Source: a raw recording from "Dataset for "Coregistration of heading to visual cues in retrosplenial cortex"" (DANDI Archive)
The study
The authors image calcium activity through a cranial window in posterior dysgranular retrosplenial cortex of awake, head-fixed mice inside a round, air-floated chamber with visual cues on its wall. They ask how this cortex relates the sense of heading to visual landmarks. Across the collection, heading relative to the wall is changed by a motor turning the chamber, by the mouse moving it, or by turning the mouse; local excitatory neurons or incoming axons are imaged.

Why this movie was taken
It is one of many recordings, from the condition where the mouse moves the chamber freely with its paws. Female SKKS125 expresses GCaMP6s in excitatory neurons (Slc17a7-Cre; brighter when calcium rises). One greyscale two-photon panel, 920 nm excitation, 1.63 µm per pixel (about 780 µm across). 150 frames, 0.4 s apart, 0-59.6 s, excerpted from a longer recording; each averages 4 raw frames, so fast events are blurred. Timing assumes 10 raw frames/s (the file states about 20). Rigid sideways motion correction, light smoothing, fixed contrast; focus shifts remain. No imposed stimulus times are listed. Logged heading stays at 138-147 degrees and mean floor speed at 0-3 mm/s; cue positions and lighting are not given. The excerpt was not chosen for its content.

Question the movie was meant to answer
Which cells change brightness, when, and does any change accompany the logged heading or movement?

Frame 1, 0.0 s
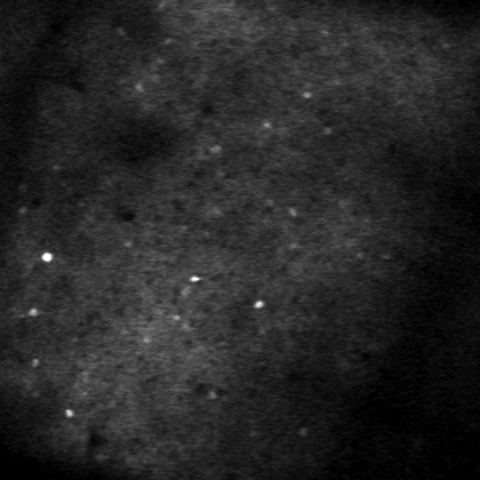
Excitatory neurons of dysgranular retrosplenial cortex fill this field, embedded in a felt of their own dendrites and axons. Known work places this area between visual cortex and the head-direction system, where it can tie the sense of heading to landmarks. When one of these neurons fires, calcium enters through voltage-gated channels and binds GCaMP6s, which brightens within a few hundred milliseconds and fades over a second or more, so bursts register better than single spikes. The experiment asks which neurons fire as the mouse turns the cue-bearing chamber around itself; here logged heading spans only about nine degrees, so a heading-tuned population would be sampled over a narrow slice of its range.

At this moment the population looks sparsely active: a handful of compact cell bodies, roughly 10-20 µm across, stand far above the rest, a dozen or more are faint, and most neurons merge into the diffuse neuropil glow. Dark gaps and broad shadows are probably blood vessels in or above the plane. One frame cannot separate firing from high resting fluorescence. The roundest, brightest cell may hold excess indicator, but its centre is clipped at the display ceiling, so its even filling proves nothing and only its rim can report a calcium change.

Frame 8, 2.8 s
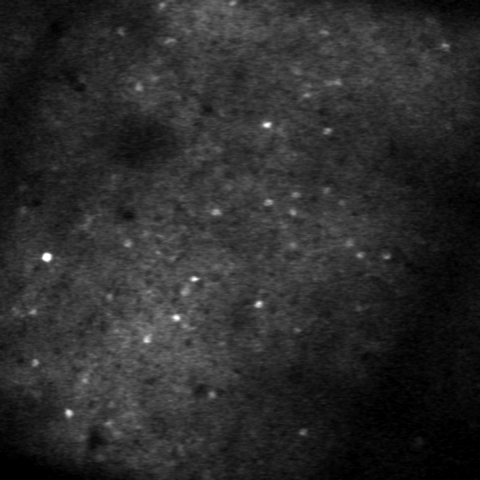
Over these 2.8 s, a scattered subset of excitatory neurons raises its calcium, most likely by firing short bursts. The rises are staggered. In the densely glowing neuropil, one soma brightens by 2.0 s and holds, while a neighbour about 60 µm away climbs clearly only by 2.8 s. Another, far off in the upper middle of the field, climbs from 1.6 s with its largest step at 2.4 s, and several faint cells in the central field emerge around the same time. Steps within a few frames followed by persistence fit GCaMP6s's fast rise and slow decay.

A few cells fade meanwhile, including one near an edge of the field, probably calcium clearing after earlier firing. A slight focus shift could explain some of the faint cells appearing and others vanishing together, but less easily the staggered rises. The round cell is not truly steady: its centre is clipped, but its rim brightens by about a quarter at 2.0-2.4 s while a thin process shows beside it, so it may be spiking too.

With heading nearly fixed, heading alone is unlikely to recruit these cells; small paw movements, arousal or ongoing network activity remain possible.

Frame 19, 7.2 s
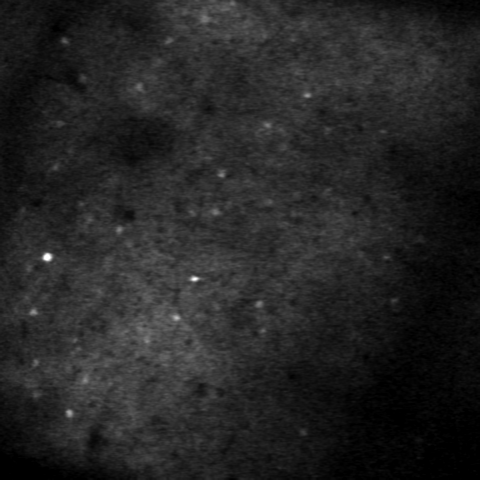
The active set shrinks and turns over: most neurons that were bright at 2.8 s, or joined soon after, lose calcium by 7.2 s, while a few fire at their own times. The bright upper-middle neuron stays high until about 4.8 s, then fades to a weak signal by 7.2 s, and the central cluster dims over a similar period. Such slow declines fit calcium extrusion and GCaMP6s unbinding once firing stops.

Two neurons probably burst again. One in the glowing neuropil falls from 3.6 s and rebounds sharply by 6.4 s; another, near the lower edge, dims by 4.4 s and recovers by 6.4 s. Between them, a third flares at 3.6 s along with a short attached process, possibly a dendrite, and decays. A previously silent central neuron appears at 6.4 s.

The neuropil glow falls by about a fifth after 5 s, as it would if local axons and dendrites quieted, and the round cell's unclipped rim dims by about a quarter with it. A small depth change could add to these losses, and because it moves some cells out of the plane and others in, opposing changes alone cannot exclude it. With heading nearly constant, this turnover probably reflects ongoing network activity or small movements.

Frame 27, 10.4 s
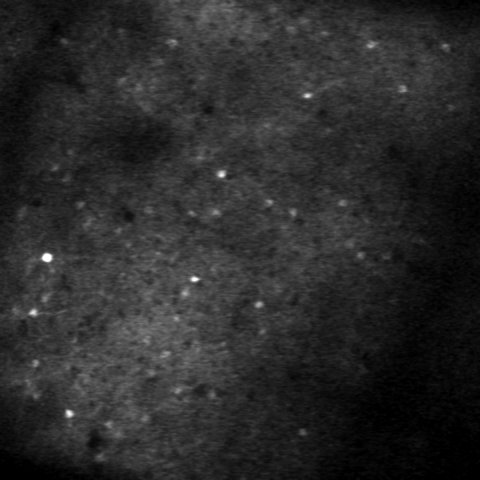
After about 1.5 s with little change, many excitatory neurons brighten between 8.8 and 10.4 s, a broader recruitment that probably reflects shared drive. Several central cells emerge by 10.0 s. The central neuron that appeared earlier doubles its signal by 10.4 s, as two upper cells that were faint or invisible also rise. The lower neuron near the edge climbs too, and its burst-and-recover pattern makes renewed firing plausible.

Other cells fade over the same period, including one in the glowing neuropil and a few near the large shadow. Fine processes, probably dendrites or axons, sharpen beside one soma near the edge that is itself brightening, as calcium filling the neurite would produce. The vessels and small dark profiles keep their contrast, so a depth change large enough to expose this many cells is unlikely, though a slight one is not excluded. The round cell looks larger because its unclipped rim brightens by about three quarters from 8.8 to 10.4 s, in step with the population.

Logged heading drifts by only a few degrees here, and nothing ties either group to it.

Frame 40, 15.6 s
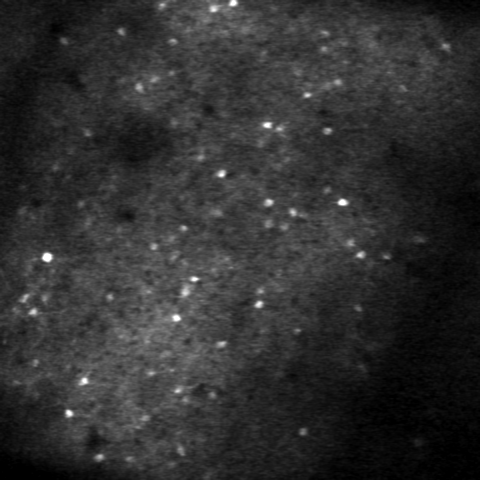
Individual excitatory neurons fire at separate times and several stay active, before a broader group joins near the end. A neuron right of centre climbs steeply between 10.4 and 11.6 s and stays bright to 15.6 s; a second, in the glowing neuropil, doubles by 12.8 s and also holds. GCaMP6s would probably have faded noticeably over about 3 s after one brief burst, so repeated firing is likely, though saturation hides detail. A third, the upper-middle neuron, rises at 12.8-13.2 s, eases, and rises again at 15.6 s, as two bursts would. Meanwhile upper neurons recruited by 10.4 s fade by about 13 s.

Between 14.8 and 15.6 s many scattered somata emerge or strengthen, including one at the lower edge of the neuropil that doubles in the last 0.4 s. Synchronous input is the simplest reading, because the dark vessels barely change; a small depth shift could contribute. Sustained activity could suit heading-tuned cells held at one heading. The steep right-of-centre rise overlaps a logged drift from 141 to 138 degrees, but one coincidence with so small a turn cannot show a heading response.

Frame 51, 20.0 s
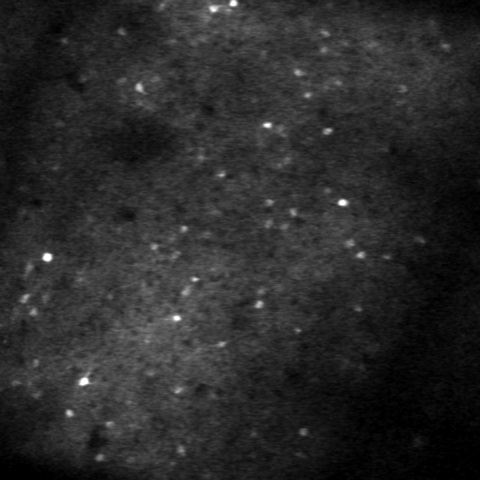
The broader active group first peaks, then mostly quiets, while a few excitatory neurons stay high or join on their own schedule. At 16.0-16.8 s, thin processes arch away on both sides of the round cell as its unclipped rim reaches its widest, and short branches fan from the bright neuropil neuron at 16.4 s. These fade within about 2 s and the rim loses about a quarter by 20.0 s, as expected when bursts fill dendrites with calcium that is then cleared.

A central neuron loses much of its signal by about 17.6 s and then dims slowly, and several cells below it fade mainly after 18.4 s. The neuropil glow falls too, which fits less activity in local axons and dendrites. Against that trend, a neuron in the upper field emerges by 16.4 s, steps up again at 18.0 s and persists. A soma at the lower edge of the neuropil stays large and bright, with a short process that is probably its calcium-filled dendrite.

Two bright central neurons hold throughout, suggesting repeated firing or high resting fluorescence. Such divergence under nearly constant heading argues against one shared heading signal driving these changes.

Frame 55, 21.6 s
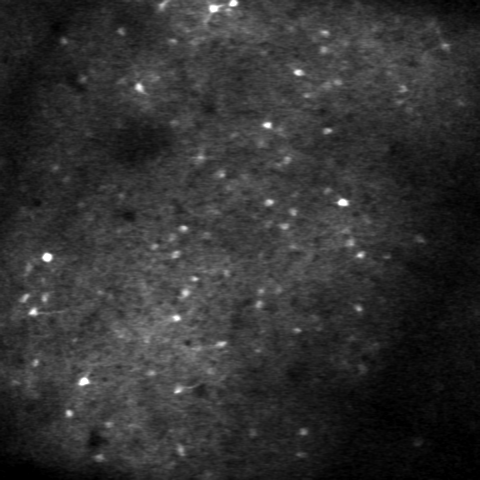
Another scattered group of excitatory neurons brightens, probably through renewed firing, with far more cells gaining than losing signal. In the central field, one faint soma strengthens by 20.8 s and holds, and its neighbour just below the small bright pair builds more gradually to 21.6 s. An upper neuron also rises from 20.8 s and is clearly brighter by the end. These staggered rises in cells already visible fit separate bursts, while a few others, including a central soma and an upper one, fade.

Existing neurites, probably dendrites, become visible beside several somata. The clearest, about 50 µm long by 21.2 s in the cluster below the round cell, runs from a soma that doubles its own signal between 20.8 and 21.6 s, so calcium filling the neurite after a burst is the likelier explanation. Growth could not be this fast, and the dark vessels keep their contrast, so there is no sign of a depth change large enough to expose it. With heading nearly fixed, brief arousal or shared local input could explain the group.

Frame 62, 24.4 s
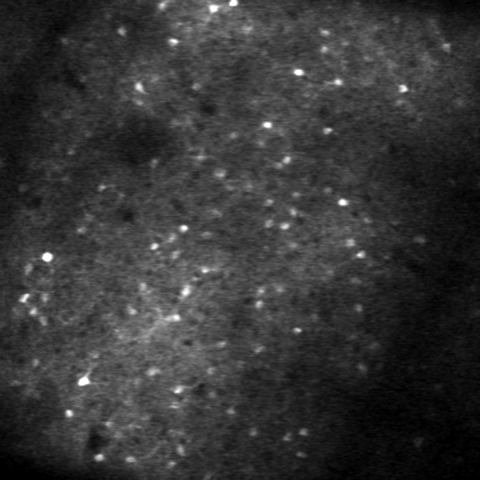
The population enters a much more active-looking state: the number of distinct somata rises by roughly a quarter to two fifths in under 3 s, mostly after about 22.4 s. Firing is best supported in somata already faintly visible: one at the left of the central group climbs by 23.2 s and keeps strengthening, while an upper-right neuron and another near the top become bright only by about 24 s. Their neighbours do not all follow. In the central group one soma fades as another about 25 µm away rises, and two lower-field cells fade, which fits separate inputs or firing histories better than one shared drive.

Faint somata also appear around the glowing neuropil. The bright neuron there regains a fan of fine processes, and the soma at its lower edge shows a longer attached process, probably a dendrite filling with calcium. The long neurite below the round cell vanishes by 22.4 s as its soma declines. The fine background pattern shifts slightly here, so a small change of depth may have exposed some newcomers, but vessels and most dark profiles keep their contrast. Logged heading holds near 145 degrees and the floor barely moves, so neither explains the recruitment.

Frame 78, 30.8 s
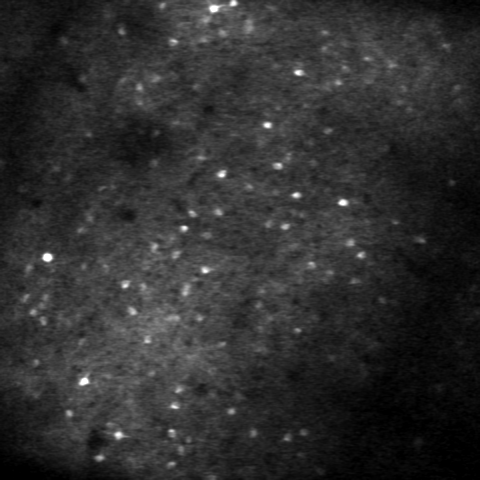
The active set turns over again, with excitatory neurons peaking one after another. Near the lower left edge, one soma gives a nearly complete transient: it jumps by 24.8 s, stays high to about 26.4 s and is back near its starting level by 29.6 s, as GCaMP6s reports a burst. The upper-right neuron that brightened just before 24.4 s fades from about 26 s, and the bright neuropil neuron loses its soma signal and fan of processes together by 30.8 s, as expected when firing stops and calcium is cleared. A neuron beside the dense neuropil is highest from 27.6 to 29.2 s and then declines, while two central neurons strengthen by about 28.8 s, probably through repeated bursts.

In a close central pair under 20 µm apart, the upper soma dims as the lower one brightens, so even near neighbours do not share a time course. The neuropil glow peaks near 26 s and falls by 30.8 s, which fits quieter local axons and dendrites; little change in the dark vessels points to depth as a minor factor. A late rise against that dimming, beside the lower dark shadow, favours real firing. Nothing links this sequence to heading.

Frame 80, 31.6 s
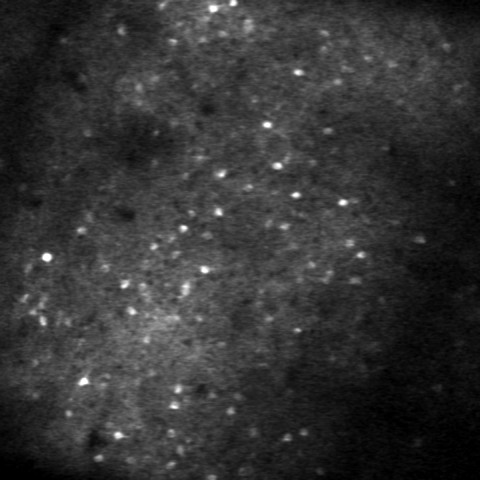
Many excitatory neurons gain signal within 0.8 s and only a few lose it, probably a shared rise in activity with individual bursts on top. In the central group, one soma is little changed at 31.2 s and then nearly doubles by 31.6 s, while a neuron about 45 µm away fades. A faint neuron above and beside the round cell instead strengthens over both steps, as does one in the cluster below it. Abrupt rises fit GCaMP6s responding to a burst, and the gradual ones could be summed spikes.

The neuropil glow recovers at the same time, reversing the dip at 30.8 s, which fits renewed activity in local axons and dendrites. The dark vessels and small dark profiles do not change beyond frame-to-frame noise, so a depth change is a weak explanation here. The few losses, about a third at most over 0.8 s, are within what GCaMP6s decay allows. Common drive from arousal or local input is plausible; there is no evident link to heading, which stays at 147 degrees.

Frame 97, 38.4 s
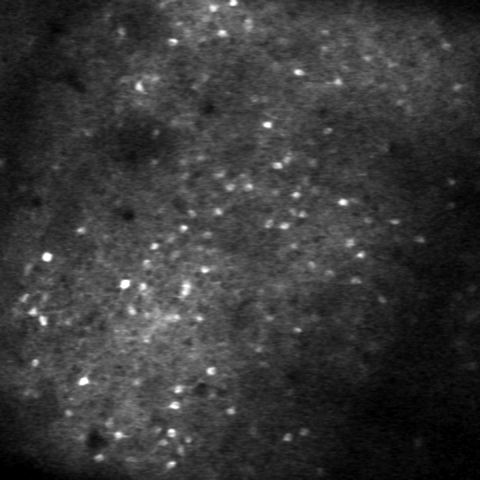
Excitatory neurons keep firing in sequence, and one gives an unusually clean calcium transient. At the lower margin of the dense neuropil, a faint soma brightens by 34.0 s, stays high through about 36.0 s, then fades nearly to its starting level by 37.6 s. A quick rise and a decay of seconds fit a burst reported by GCaMP6s, and nearby cells do not share the time course.

Beside the large lower shadow, another soma fades from 31.6 s to a low near 35.6 s and then fires again, more than doubling by 36.8 s. Just above the neuropil, a neuron climbs from about 36.0 s to its brightest near 38.4 s, probably summing successive bursts. Near the top, one neuron builds to a peak at 35.6 s and ebbs slowly.

Several central somata, and one beside the smaller dark vessel profile in the lower field, emerge or strengthen only at 38.0-38.4 s. The dark vessels hardly change with them, so shared input is likelier than a depth shift. With heading nearly fixed, the staggered onsets favour ongoing network activity over a shared heading signal.

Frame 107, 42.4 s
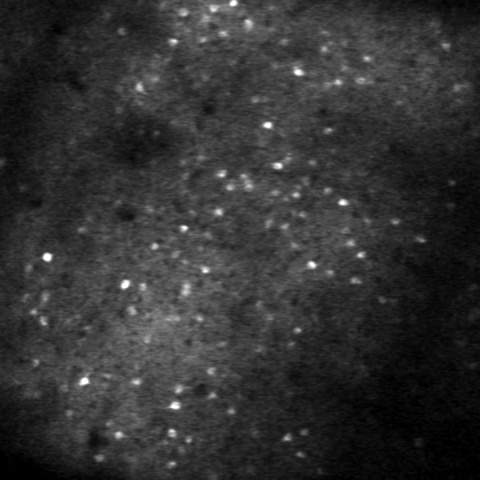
The population reaches its most active moment near 40.4 s, when more somata are distinct than at any earlier time, and then eases. The neuron just above the dense neuropil stays near its brightest until about 40.8 s and then loses roughly a fifth, a modest decline that fits calcium clearance as its bursts thin out. Below the neuropil, a soma roughly doubles between 38.4 and 41 s and partly holds. An upper neuron jumps from faint to bright by 40.8 s.

The clearest late event is right of centre: a soma that had risen and ebbed near 40 s brightens sharply between about 41.2 and 41.6 s and stays bright at 42.4 s, while most neighbours barely change, so a new burst in that one neuron is likely.

The neuropil glow dims by 42.4 s along with several somata in the left cluster, as less activity in local dendrites and axons would cause; the dark vessels keep their contrast. The rises against that dimming are firm evidence of firing, and with heading within two degrees, nothing ties them to it.

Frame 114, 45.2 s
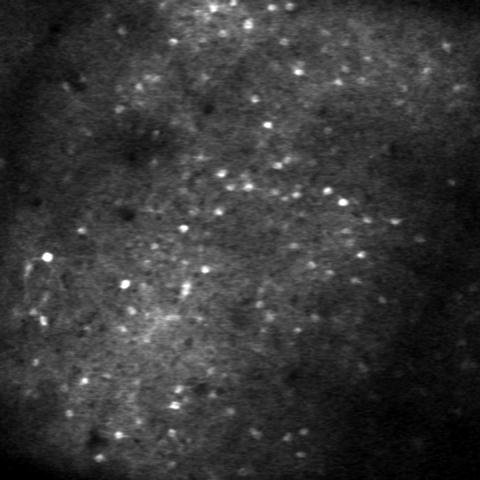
The active set turns over again, with one excitatory neuron giving the clearest new burst. Right of centre, a soma climbs by 43.2 s, is strongest around 44.4 s and stays high at 45.2 s, while a bright neuron about 30 µm away stays bright. Below these, a neuron that was bright at 42.4 s loses about a third by 43.6 s and half by 45.2 s, a pace that calcium clearance explains without a depth change. At the left edge of the dense neuropil, an almost silent soma steps up at 44.4 s and holds, while in the lower centre a faint soma emerges by 43.2 s, peaks by about 44 s and then weakens, as a brief burst would.

By 45.2 s, fine neurites, probably dendrites or axons, stand out beside the round cell and the dense neuropil glows more strongly, while several lower somata fade. The round cell's centre is clipped, but its rim brightens by about a fifth between 43.6 and 45.2 s as those neurites appear, so a burst filling its dendrites is plausible. With little logged rotation, local or arousal-related activity remains more plausible than a heading response.

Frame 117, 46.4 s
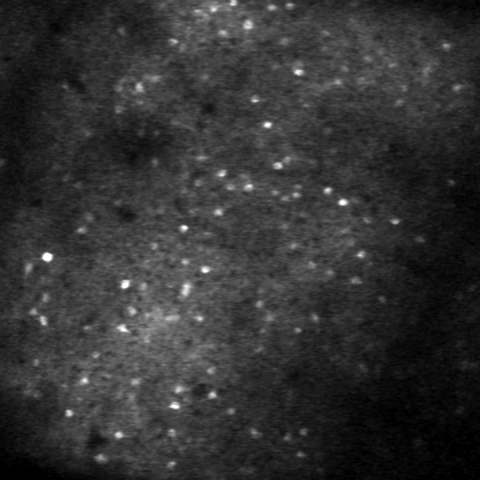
A few excitatory neurons probably start new bursts while the wider population loses signal, as expected if shared drive ebbs. The clearest rise is at the left edge of the dense neuropil, where a soma changes little at 45.6 s, about doubles by 46.0 s and holds at 46.4 s. A weak soma above the neuropil also jumps by 46.0 s, then eases slightly, while one beside a dark vessel-like spot in the lower field nearly doubles from 45.6 s. These offset onsets favour separate firing, and the spot beside the last cell does not change beyond frame noise, so its rise is secure as well.

The right-of-centre neuron that burst near 44.4 s dims modestly while its bright neighbour stays bright, consistent with calcium clearance. The round cell's rim is widest at 45.6 s and then shrinks as the neurites beside it fade, within about 1 s. This shared time course fits calcium rising and clearing in the cell and its dendrites, although clipping hides the soma itself. No heading response is evident.

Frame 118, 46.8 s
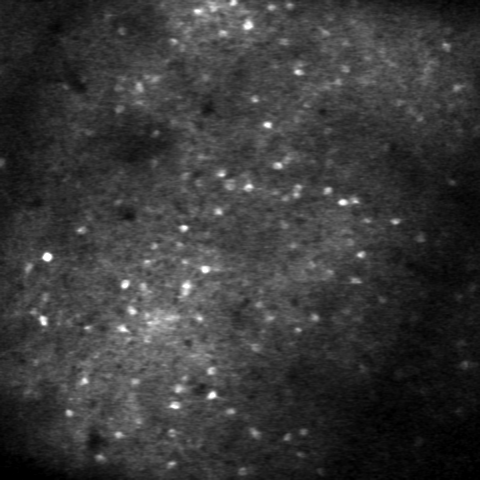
Many excitatory neurons gain calcium signal together within 0.4 s and few lose it, probably a brief synchronous recruitment. The strongest responses come from cells spread across the field. The soma beside the dark vessel-like spot in the lower field brightens by about half, adding to its earlier burst. A soma about 20 µm from the bright neuron right of centre goes from barely visible to bright, and faint ones above and within the dense neuropil, as well as one below the round cell, rise in the same step. Above the neuropil, the upper part of a close bright pair strengthens while the lower part does not, as separate firing in two touching cells would allow.

The neuropil glow rises too, as it would if local axons and dendrites joined. The dark vessels and small dark profiles do not change detectably, so a depth change is unlikely to have exposed these cells. The losses are mostly in dim cells, and those in bright cells stay within the range of GCaMP6s decay. Shared local input or arousal could synchronise the group; logged heading stays near 146 degrees, so no link to it is visible.

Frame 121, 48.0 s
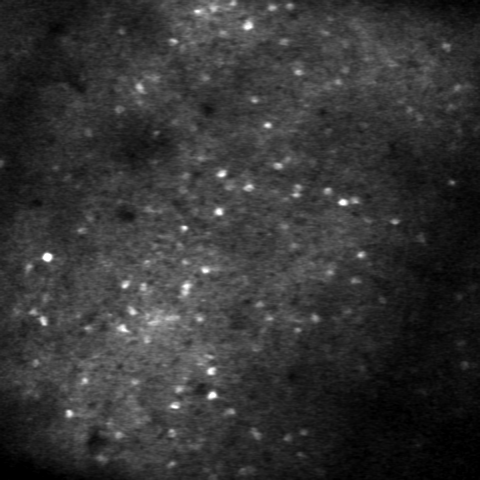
A few excitatory neurons gain calcium while more of their neighbours lose it, and the best-supported burst is in the lower field. There, a soma about 40 µm above the neuron beside the dark vessel-like spot brightens by 47.2 s, climbs again by 47.6 s and holds, while that lower neuron stays bright. A central neuron also rises by 47.2 s and holds, and another about 60 µm above it strengthens by 47.6 s, as does one near the lower left edge. These offset onsets, in cells already visible, fit separate bursts summing in GCaMP6s.

In the close pair above the dense neuropil, the lower part briefly catches up at 47.6 s, but the upper part leads again by 48.0 s, so the two cells keep firing separately. The wider losses follow the group rise at 46.8 s and look like calcium clearing after it, since the vessels and small dark profiles keep their contrast. Heading changes by at most a degree or two, and offers no clear explanation.

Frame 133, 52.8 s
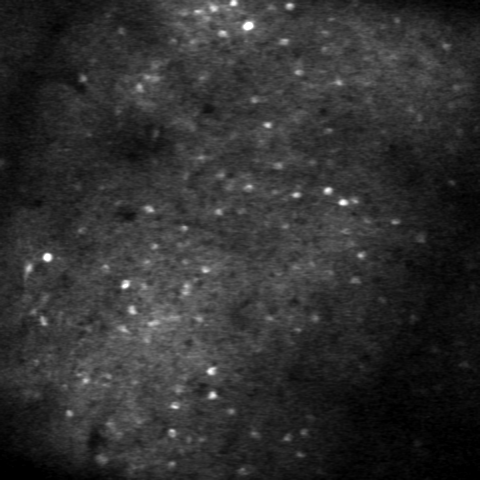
Excitatory neurons around the dense neuropil fire in sequence, and one gives a nearly complete calcium transient. Almost 100 µm from the round cell, a soma not visible at 48.0 s is bright by 48.8 s, holds to about 50.4 s and is faint by 52.8 s, as GCaMP6s would report a burst followed by calcium clearance. The soma at the neuropil's left edge, which brightened at 46.0 s, has largely faded by 50.4 s. Above it, one neuron builds to a high level by 52.0 s, probably summing bursts, while another peaks near 51.2 s and declines.

Right of centre, the neuron that burst near 44.4 s probably fires again, more than doubling at 52.0 s beside its still-bright neighbour. Two bright central cells lose most of their signal.

A soma beside the round cell gains a tapering process by 52.0 s. Its own signal nearly doubles from 51.2 s as the process appears, so calcium filling a dendrite is the likelier reading, though a slight depth shift is not excluded. These separate time courses offer no sign of a shared heading signal.

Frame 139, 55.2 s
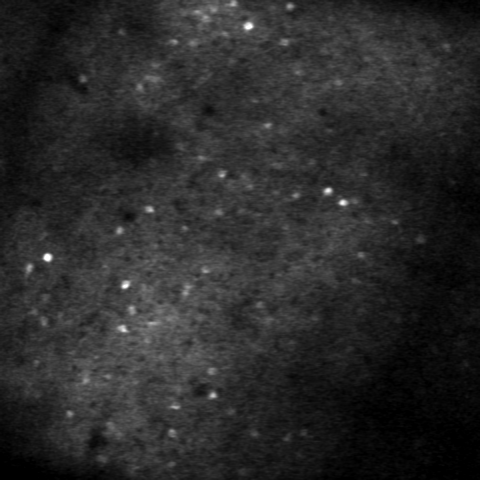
The population quiets sharply: over 2.4 s many excitatory neurons lose signal, few gain, and the number of distinct somata falls by a quarter or more. Most fades run over 1-2 s, as calcium clearance after reduced firing would predict. In the lower field, the upper neuron of the vessel-side pair, active since about 47.6 s, loses about two thirds of its signal, and its partner about a third. The neuropil glow dims and the round cell's unclipped rim shrinks too, so the decline is shared. Vessels and small dark profiles keep most of their contrast, which makes a large depth change unlikely, although an overall loss of optical signal could add to it.

At least two neurons probably start bursts against the trend. At the left edge of the dense neuropil, a soma strengthens slightly by 54.4 s, brightens sharply by 54.8 s and holds; it is probably the neuron that fired near 46.0 s, so this would be a repeat burst. About 125 µm from the round cell, a soma last active before 16 s reappears by 54.0 s, grows to 54.4 s and persists, while a central neuron jumps at 54.8 s.

Logged heading stays at 145-146 degrees and floor speed near 2 mm/s, so the collapse accompanies neither.

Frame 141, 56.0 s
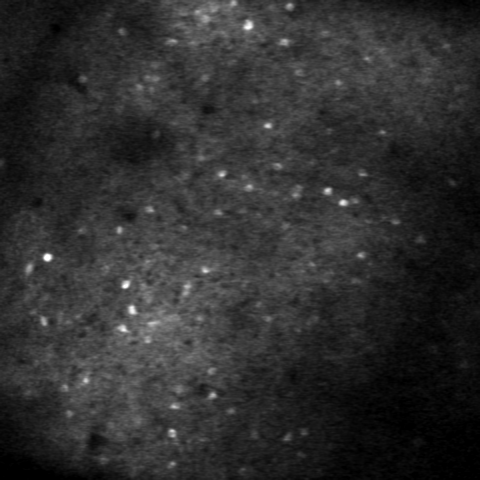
Many excitatory neurons gain signal together and very few lose it, partly reversing the quiet state at 55.2 s, probably as shared drive returns. The best-supported burst is at the left edge of the dense neuropil, where a soma lying about 35 and 45 µm from two already bright neurons nearly doubles by 55.6 s and climbs again by 56.0 s while they stay nearly steady. Spikes summing in GCaMP6s fit that stepwise rise. An upper-central neuron also brightens by 55.6 s and largely holds, as does one near the lower edge.

Several faint central and right-hand somata emerge in the same frames, and the neuropil glow recovers with them. The dark vessels and small dark profiles do not change beyond noise, so renewed activity is a better explanation than a change of depth. A thin curved neurite near the lower left shows only at 55.6 s, too briefly to assign to calcium or movement. A few cells elsewhere keep declining, so the drive is not uniform. Arousal could produce such a shared gain; heading, unchanged at about 146 degrees, offers no clear explanation.

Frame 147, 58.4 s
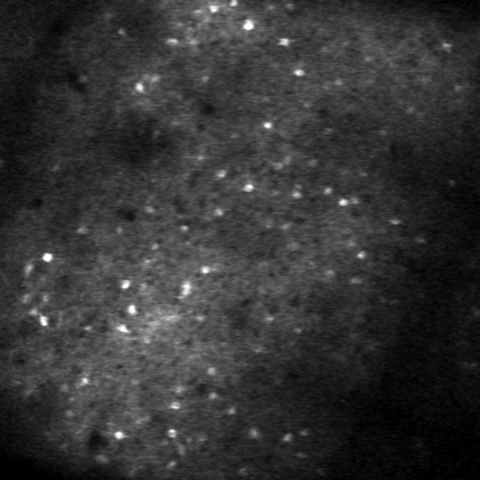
Excitatory neurons start bursts one after another, and a broader group then joins at 58.0 s, probably through shared input. The clearest single event is beside the large shadow at the lower edge, where a soma barely above background at 56.0 s appears by 57.2 s and strengthens to 58.0 s, as successive spikes summing in GCaMP6s would produce. The close pair above the dense neuropil builds from 57.2 s and is brightest at 58.4 s. At the neuropil's left edge, a cell that had been fading since 56.0 s fires again at 58.0 s.

Also at 58.0 s, two upper neurons jump from faint to bright. About 105 µm below the round cell, a soma strengthens to 58.4 s, while small somata or processes emerge around it. Meanwhile one of the bright right-of-centre neighbours dims and the other holds, so the gain is not uniform. The neuropil glow rises too, and the dark vessels and small profiles keep their contrast, so most newcomers are probably active rather than newly exposed. Logged heading changes by no more than a degree or so and offers no clear explanation.

